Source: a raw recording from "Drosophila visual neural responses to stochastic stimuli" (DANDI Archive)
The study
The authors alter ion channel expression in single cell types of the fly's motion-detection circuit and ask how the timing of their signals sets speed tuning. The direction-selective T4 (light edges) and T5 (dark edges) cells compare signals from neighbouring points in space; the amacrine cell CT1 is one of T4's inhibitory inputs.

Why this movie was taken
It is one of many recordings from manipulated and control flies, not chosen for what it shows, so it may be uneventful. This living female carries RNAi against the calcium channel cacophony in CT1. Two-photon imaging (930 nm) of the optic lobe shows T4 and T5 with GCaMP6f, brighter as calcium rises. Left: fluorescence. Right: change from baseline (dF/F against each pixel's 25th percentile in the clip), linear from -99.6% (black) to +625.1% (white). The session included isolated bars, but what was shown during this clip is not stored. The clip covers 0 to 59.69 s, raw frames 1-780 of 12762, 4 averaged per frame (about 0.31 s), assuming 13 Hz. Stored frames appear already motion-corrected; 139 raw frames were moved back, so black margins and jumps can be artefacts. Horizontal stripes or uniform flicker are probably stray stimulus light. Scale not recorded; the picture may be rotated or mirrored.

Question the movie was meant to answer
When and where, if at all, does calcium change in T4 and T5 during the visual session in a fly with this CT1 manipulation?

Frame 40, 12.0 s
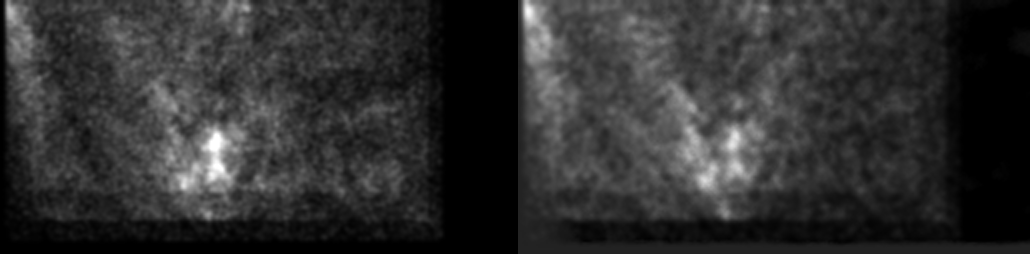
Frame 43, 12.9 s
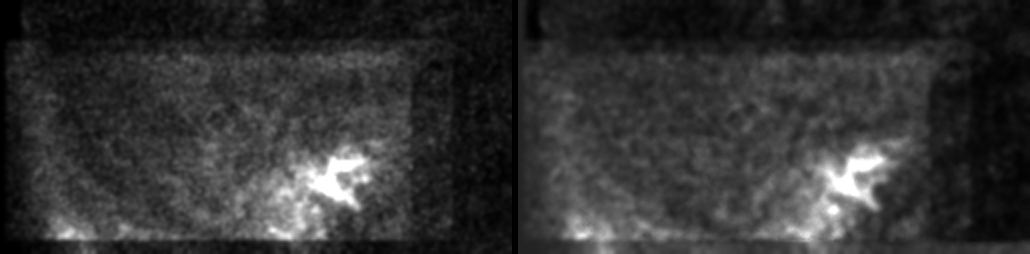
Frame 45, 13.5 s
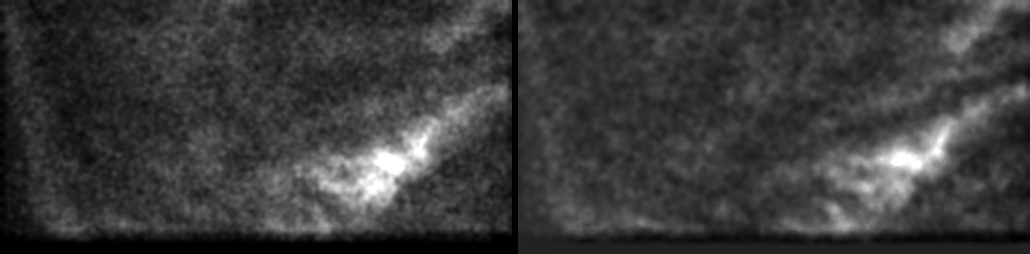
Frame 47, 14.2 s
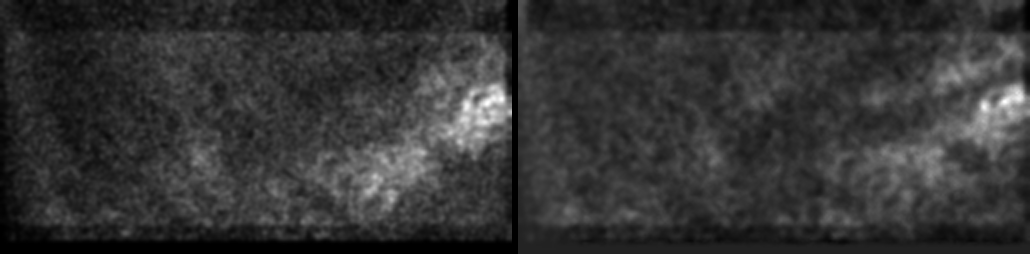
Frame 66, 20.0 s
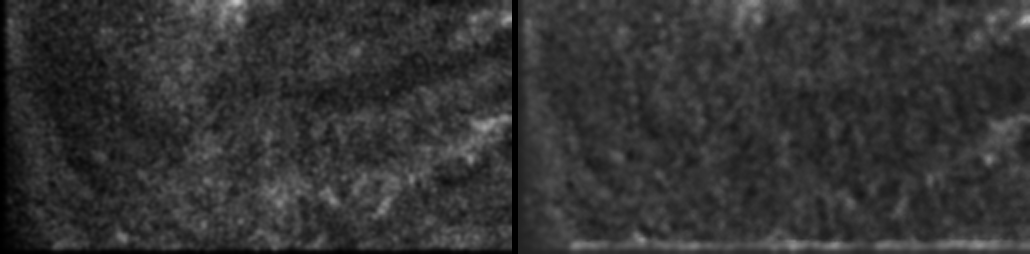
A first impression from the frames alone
The stray-light level may be a hidden stimulus record: waves 1 and 3 as light edges (T4), waves 2 and 4 as dark edges (T5). Seen: the even whole-field excess rises around wave 1 and stays high until about 22 s. It is gone after wave 2 (28.9-32.3 s), rises again with wave 3 and stays up, then is gone after wave 4 (51.1-56 s). It seems to start rising again at 59.7 s. Inference: if this excess is screen light, waves 1 and 3 are edges that leave the screen bright, and waves 2 and 4 are edges that leave it dark. By established knowledge, T4 would then carry waves 1 and 3 and T5 waves 2 and 4, giving outward and inward motion for each polarity. The clip would hold a T4/T5 separation that the driver line does not provide. That matters because CT1 cacophony knockdown could affect the two cell types differently. The light falls gradually, partly before wave 4, so the match is not perfect.

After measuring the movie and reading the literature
Background glow marks light and dark moving edges
A faint whole-picture glow rises and falls on nearly the same schedule in six of six flies, and a strip resembling the T4 input layer answers only the waves near its rises (three flies clearly, this one weakly), so the recording probably opens with alternating light and dark moving edges, although no stimulus log confirms it.

What could not be tested comes first. No stimulus log is stored, no pixels are certainly outside tissue, and a pixel-by-pixel polarity test is null in this movie. The conclusion rests on timing and on other flies.

T4 answers moving light edges and T5 moving dark edges (established; PMC5582866). A driver labelling both cannot separate them unless the stimulus is known. The first reader proposed that an even background glow reveals it.

The glow is real. Dark pixels go from about 75-80 to 137-139 raw units in two plateaus, return to baseline at 29-32 and 51-56 s, and rise again near 58 s. At 37-43 s it adds about 71 units to bright and dim pixels alike; at 16-20 s calcium is mixed in. Fixed display contrast, averaging and frame shifts cannot make such plateaus, although they distort single frames.

It repeats in six of six flies of three labelled genotypes. In calcium-poor pixels with margins masked, the five others correlate with this movie at a mean of 0.90, against at most 0.27 for 1,000 random time shifts. A timetable shared across flies points to the stimulus, not to one brain or the CT1 manipulation. The light rises before waves 1 and 3; it begins to fall before waves 2 and 4 and is gone after them, as expected if an edge crosses a wide screen, which was not tested.

Polarity was then checked without the light. A left-edge strip fires in waves 1 and 3 and hardly in 2 and 4, clearly in three of six flies and weakly here; a lower-right region mostly reverses this in two, one of which also answers wave 1 at about half strength. In this movie waves 1 and 2 sweep one way and 3 and 4 the other, so such a strip is choosing polarity, not direction. Preference learned on waves 1 and 2 predicts waves 3 and 4 in three of six flies and fails in three. Without the strips it stays positive in only two. The reversal of wave 3 is also weak in four other flies and absent in one.

So the schedule and its reading as alternating light and dark edges are well supported. That T4 carries waves 1 and 3, and T5 waves 2 and 4, in the bands of this movie follows from known biology and is not shown locally. The naming of strip and region as T4 and T5 dendrites, and of the glow as projector light, is inferred.

Opening T4/T5 sessions with light and dark edges to sort the cells is described practice elsewhere (PMC13211874; PMC8769539), and stimulus bleed-through is a known artefact (PMC7515906). The source paper could not be opened. What remains is practical: these clips carry a usable stimulus clock.

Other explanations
(a) Sustained or out-of-focus GCaMP fluorescence instead of screen light: about 0.06. For: dim-pixel peaks at 12.5 and 35 s coincide with waves; a multiplicative part at 16-20 s here (1.19), and at 37-43 s in other2 (1.13, offset only 14) and other3 (1.19). Against: it is mainly additive in four of six flies at 37-43 s (0.90-0.99), including this one, and lasts over 10 s after the strip has returned to baseline (other3).
(b) Focus, motion correction, frame averaging or display scaling: about 0.01 for the plateaus. Against: fixed contrast; same schedule with margins masked and in two movies listing no large moved-back shifts (other2, other4). Averaging does blur onsets to about 0.3 s, and shifts distort single frames (for example 45.5 s).
(c) Gratings, bars or one polarity: about 0.07. Against: two alternating light levels and regions that favour the waves at the rises or at the falls. Not excluded without a log.
(d) The strip's choice reflects direction or place, not polarity. Against: in this movie waves 1 and 2 run the same way and the strip answers both directions. Weakness: elsewhere the reversal is secure for wave 4 (rho -0.68 to -0.96, 6 of 6) but not for wave 3 (-0.95 here; -0.07 to -0.47 in four; +0.53 in other5).
(e) CT1 knockdown causes the pattern: not supported; three of three controls show the schedule.

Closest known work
Nearest: PMC13211874 (opened). T4/T5 recordings always started with ON and OFF edges in four directions, used to identify T4 and T5 terminals. Same idea and same place in the session; there the stimulus is known, whereas here it is inferred from stray light, and laboratory and manipulation differ.
PMC8769539 (opened): GCaMP6f in T4/T5 terminals, ON and OFF edges at 20 deg/s, pixels sorted by polarity and lobula plate layer. Same separation; stimulus known.
PMC5582866 (opened): T4 dendrites in the most proximal medulla answer increments, T5 dendrites in the inner-most lobula layer answer decrements. Supplies the anatomy.
PMC7515906 (opened): stimulus light in the detection range makes an image artefact, reduced by filters. Same artefact, not used as a stimulus record.
Left as new: only the use of this artefact to recover stimulus polarity in these archived clips.

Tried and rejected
Row-stripe test for projector modulation: no consistent frequency; cannot decide after averaging. Image margins as tissue-free pixels: they fade with baseline through motion correction. Lower-left corners of the other movies: they hold the labelled strip. Pixel polarity map: null in main, other5 and other6; in other3 it depends on the strip (rho 0.06 without it). OFF-chosen pixels (wave 2 over 1) turn to wave 4 over 3 in only 3 of 6 flies. Direction pairing of maps, strips excluded, beats both polarity pairings in main and other2; it is mixed in other3, other4, other5 and other6. Genotype comparison: not attempted; too few flies, different planes.

